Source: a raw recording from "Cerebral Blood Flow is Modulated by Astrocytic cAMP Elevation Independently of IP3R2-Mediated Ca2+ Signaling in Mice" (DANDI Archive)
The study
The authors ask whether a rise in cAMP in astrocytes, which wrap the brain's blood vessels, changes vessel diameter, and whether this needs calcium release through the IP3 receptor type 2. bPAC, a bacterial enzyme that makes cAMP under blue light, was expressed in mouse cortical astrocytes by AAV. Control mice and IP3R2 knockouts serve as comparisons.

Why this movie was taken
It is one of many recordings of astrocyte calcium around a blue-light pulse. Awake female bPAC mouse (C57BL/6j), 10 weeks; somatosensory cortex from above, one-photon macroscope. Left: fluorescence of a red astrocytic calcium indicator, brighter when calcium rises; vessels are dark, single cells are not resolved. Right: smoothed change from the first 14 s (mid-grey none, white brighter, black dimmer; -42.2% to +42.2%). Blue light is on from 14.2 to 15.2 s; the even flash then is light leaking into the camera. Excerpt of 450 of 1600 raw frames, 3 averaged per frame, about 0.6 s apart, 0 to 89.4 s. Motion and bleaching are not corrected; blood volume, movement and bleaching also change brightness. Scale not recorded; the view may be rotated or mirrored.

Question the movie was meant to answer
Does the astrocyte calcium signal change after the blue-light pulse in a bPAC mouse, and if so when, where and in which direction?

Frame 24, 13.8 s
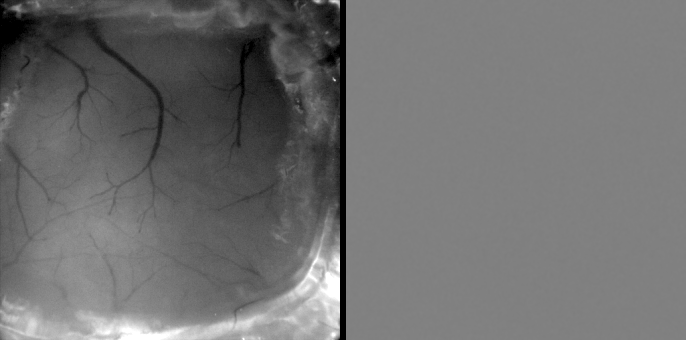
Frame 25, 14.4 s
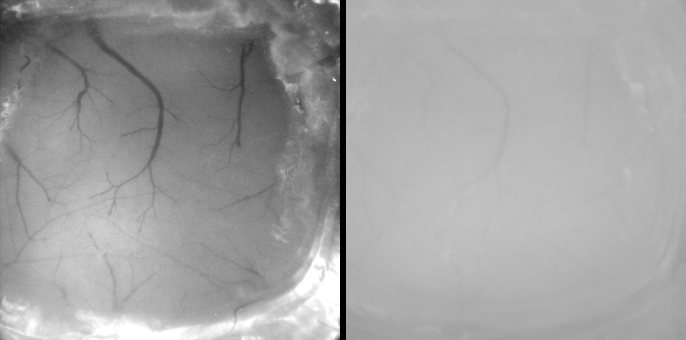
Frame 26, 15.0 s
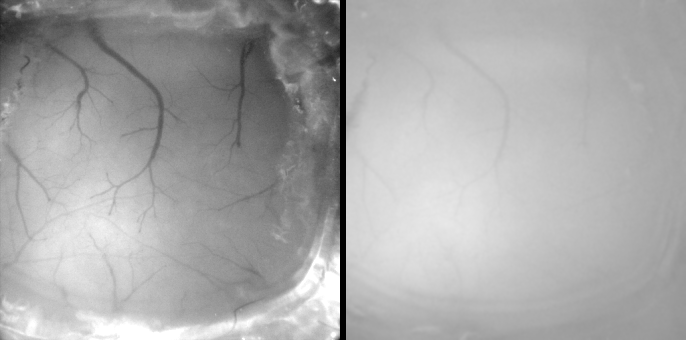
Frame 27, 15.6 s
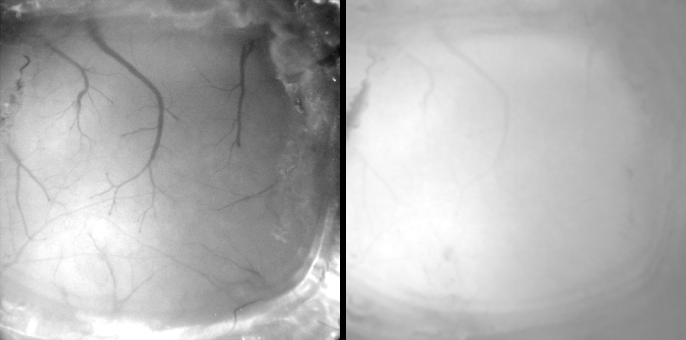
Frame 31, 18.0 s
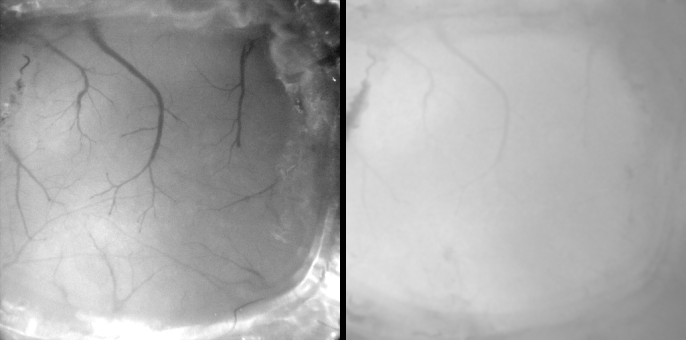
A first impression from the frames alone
Astrocyte calcium climbs across the cortex within about a second of blue light, with no travelling front. Seen: at 15.0 s the left cortex rises further while the margin dims. At 15.6 s, with leaked light over, the cortex is still far above baseline and the map ends near the window's edge; the peak is near 16.2 to 16.8 s. Established: bPAC makes cAMP directly, whereas astrocyte calcium surges are usually tied to Gq and IP3. Inference: so short a delay leaves little time for cAMP to build and act through PKA or Epac. It suggests tight coupling to stores or channels, direct entry, or a fast secondary signal such as released transmitter or ATP. The notes report one control recording without this response and four similar bPAC recordings, which weakens a light artefact but does not identify the calcium source.

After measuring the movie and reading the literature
Blue light raises astrocyte calcium within a second
In five of five recordings from three mice carrying a light-driven cAMP-making enzyme in astrocytes, the red calcium signal roughly doubled across the exposed cortex, half of it within about one second of blue light, while the single control recording showed no such rise; how cAMP would raise calcium was not tested.

Not testable here: cAMP itself, blockers, IP3R2 knockouts, and the control's construct. So the cause and mechanism of this calcium rise are inferred.

Astrocytes in this mouse carry bPAC, which makes cAMP under blue light. The reader saw red calcium fluorescence climb across the cortex within about a second of a 1 s flash, without a front, and argued this is fast for a cAMP route.

The rise is real. The control shows that leak fills frame 25, two-thirds of frame 26 and none of frame 27. In the main movie frame 27, in the dark, already holds 78-89% of the peak. Half-rise is about 1.0 s after light on and no later than 1.10 s when all of frame 25 is counted as leak, within 0.6 s bins. Averaging blurs this onset but cannot make a rise that persists in dark frames.

Details needed correction. The margin brightens too, by 440-530 units against 900-2190 in cortex. A camera pedestal hides the true size, about 76-119%, though it was measured in one mouse. Left bias is not general: one mouse has none. The less-lit right side lags slightly in 5 of 5 bPAC recordings, which suggests graded drive.

The rise occurs in 5 of 5 bPAC recordings from three mice and in 0 of 1 control at similar leak. That control's flash followed a spontaneous surge, but two bPAC recordings responded after similar surges. Photoactivation of a red indicator was the rival to beat: it relaxes in 0.6-1 s, predicting that frame 28 falls to 0.34-0.55 of frame 27. Instead it rises to 1.04-1.19 in all five. A partial contribution remains possible, since earliness follows the light pattern and some fitted decays are short. Startle is unlikely for the main rise, but the control's small late bump, 6-9 s after light, may be arousal.

bPAC-driven astrocyte calcium is the best account (about 80%). 'Too fast for PKA or Epac' is untested. The nearest opened paper shows calcium downstream of a Gs receptor in cultured astrocytes, needing adenylate cyclase and PLC and largely relayed by ATP; in vivo, β-receptor block spared noradrenaline's calcium response. Gq opto-receptor onsets were 2.8-5.7 s, under anaesthesia and another criterion, so speeds are not directly comparable.

The source, PNAS 2025 (PMC12260423), could not be opened; it probably reports the response. Only the timing may be new.

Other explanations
(1) Blue-light photoactivation of an mApple-type red indicator: about 8% as the whole signal; a partial contribution cannot be excluded. FOR: R-GECO1 brightens after a 1 s 488 nm pulse and relaxes with tau 0.56-1.0 s; jRGECO1a photoswitches; earliness follows light; some decays are fast. AGAINST: f28/f27 is 1.04-1.19 in 5 of 5, predicted 0.34-0.55; 0 of 1 control shows it at similar leak.
(2) Startle or visual arousal through noradrenaline: about 8%. FOR: awake mice; air puff raises astrocyte calcium (PMC6981284); visible LED dilates vessels in awake controls (PMC10487464). The control does show a small late rise, about +8% at f35-39 (6-9 s after light on), and small second bumps occur near f36-38 in 2 of 5 bPAC recordings (130, 123); these may be arousal. AGAINST: the main rise is much earlier and larger and is missing in the control.
(3) Leak, afterglow, motion, blood volume, averaging or clipping: about 4%. Leak explains most of f25 and part of f26, not f27 on; shifts are 0.15 px or less. A rise near 100% is too large for blood volume (established knowledge).
(4) Too fast for PKA or Epac (first reader's inference): untested; 0.6 s bins cannot separate routes.

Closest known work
Nearest opened: PMC4169180. Gs-coupled optoβ2AR in cultured astrocytes raises calcium; blocked by adenylate cyclase and PLC inhibitors, strongly reduced by apyrase or a P2Y1 blocker. Same: a cAMP-route light stimulus raises astrocyte calcium. Differs: culture, a receptor rather than bPAC. Left as new: only the in vivo, cortex-wide timing, and only if the unread source does not report it.
PMC12260423 (source; tried, not openable): same experiment, probably plots this response (inference).
PMC8019746 (opened): astrocytic Optoα1AR in vivo, 1 s blue light, calcium onset 5.71 s (0.1 mW) or 2.76 s (1 mW). Differs: Gq, urethane anaesthesia, 120% threshold criterion.
PMC10487464 (opened): Optoα1AR calcium and vessels; LED dilates vessels in awake controls.
PMC6981284 (opened): noradrenaline raises calcium through α1 and cAMP through β receptors; propranolol blocks cAMP, not calcium. This counts against a general rule that cAMP drives astrocyte calcium.
PMC12554215 (opened): red-light DdPAC in cortical astrocytes; LTP persists in IP3R2 knockouts, hemodynamic increases. No PAC-evoked calcium time course in the passages read.
PMC5544736 (opened): bPAC rapidly raises cAMP in HeLa cells.
PMC3586699, PMC13167472 (opened): blue-light photoactivation of red indicators.
PMC13355343 (opened): calcium drives cAMP in olfactory astrocytes, the reverse direction.

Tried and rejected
Leak as the whole cause: rejected, control shows none at f27. Photoactivation as the whole cause: decay prediction fails in 5 of 5. Motion: 0.15 px or less. Uniform leak subtraction for half-rise maps: the early zone coincides with the light spot, so replaced by f27/peak and an f25-bounded half-rise. Refractoriness of the control after its surge: 2 of 5 bPAC recordings responded after similar surges, so not needed, but not excluded in that animal. Clipping: change panel clips at left; left panel used and clipped pixels masked, leaving 52-100% of the tested area (48% lost in 128, 30% in 998). Projection and averaging: each frame is 3 raw frames (0.6 s), which blurs onset and mixes lit with dark frames at f26, but cannot create a rise persisting in dark frames; excerpting removes earlier and later raw frames and cannot affect f24-30. Decay fits: one failed, one gave a negative plateau; not relied on. Open copy of the source: not found.

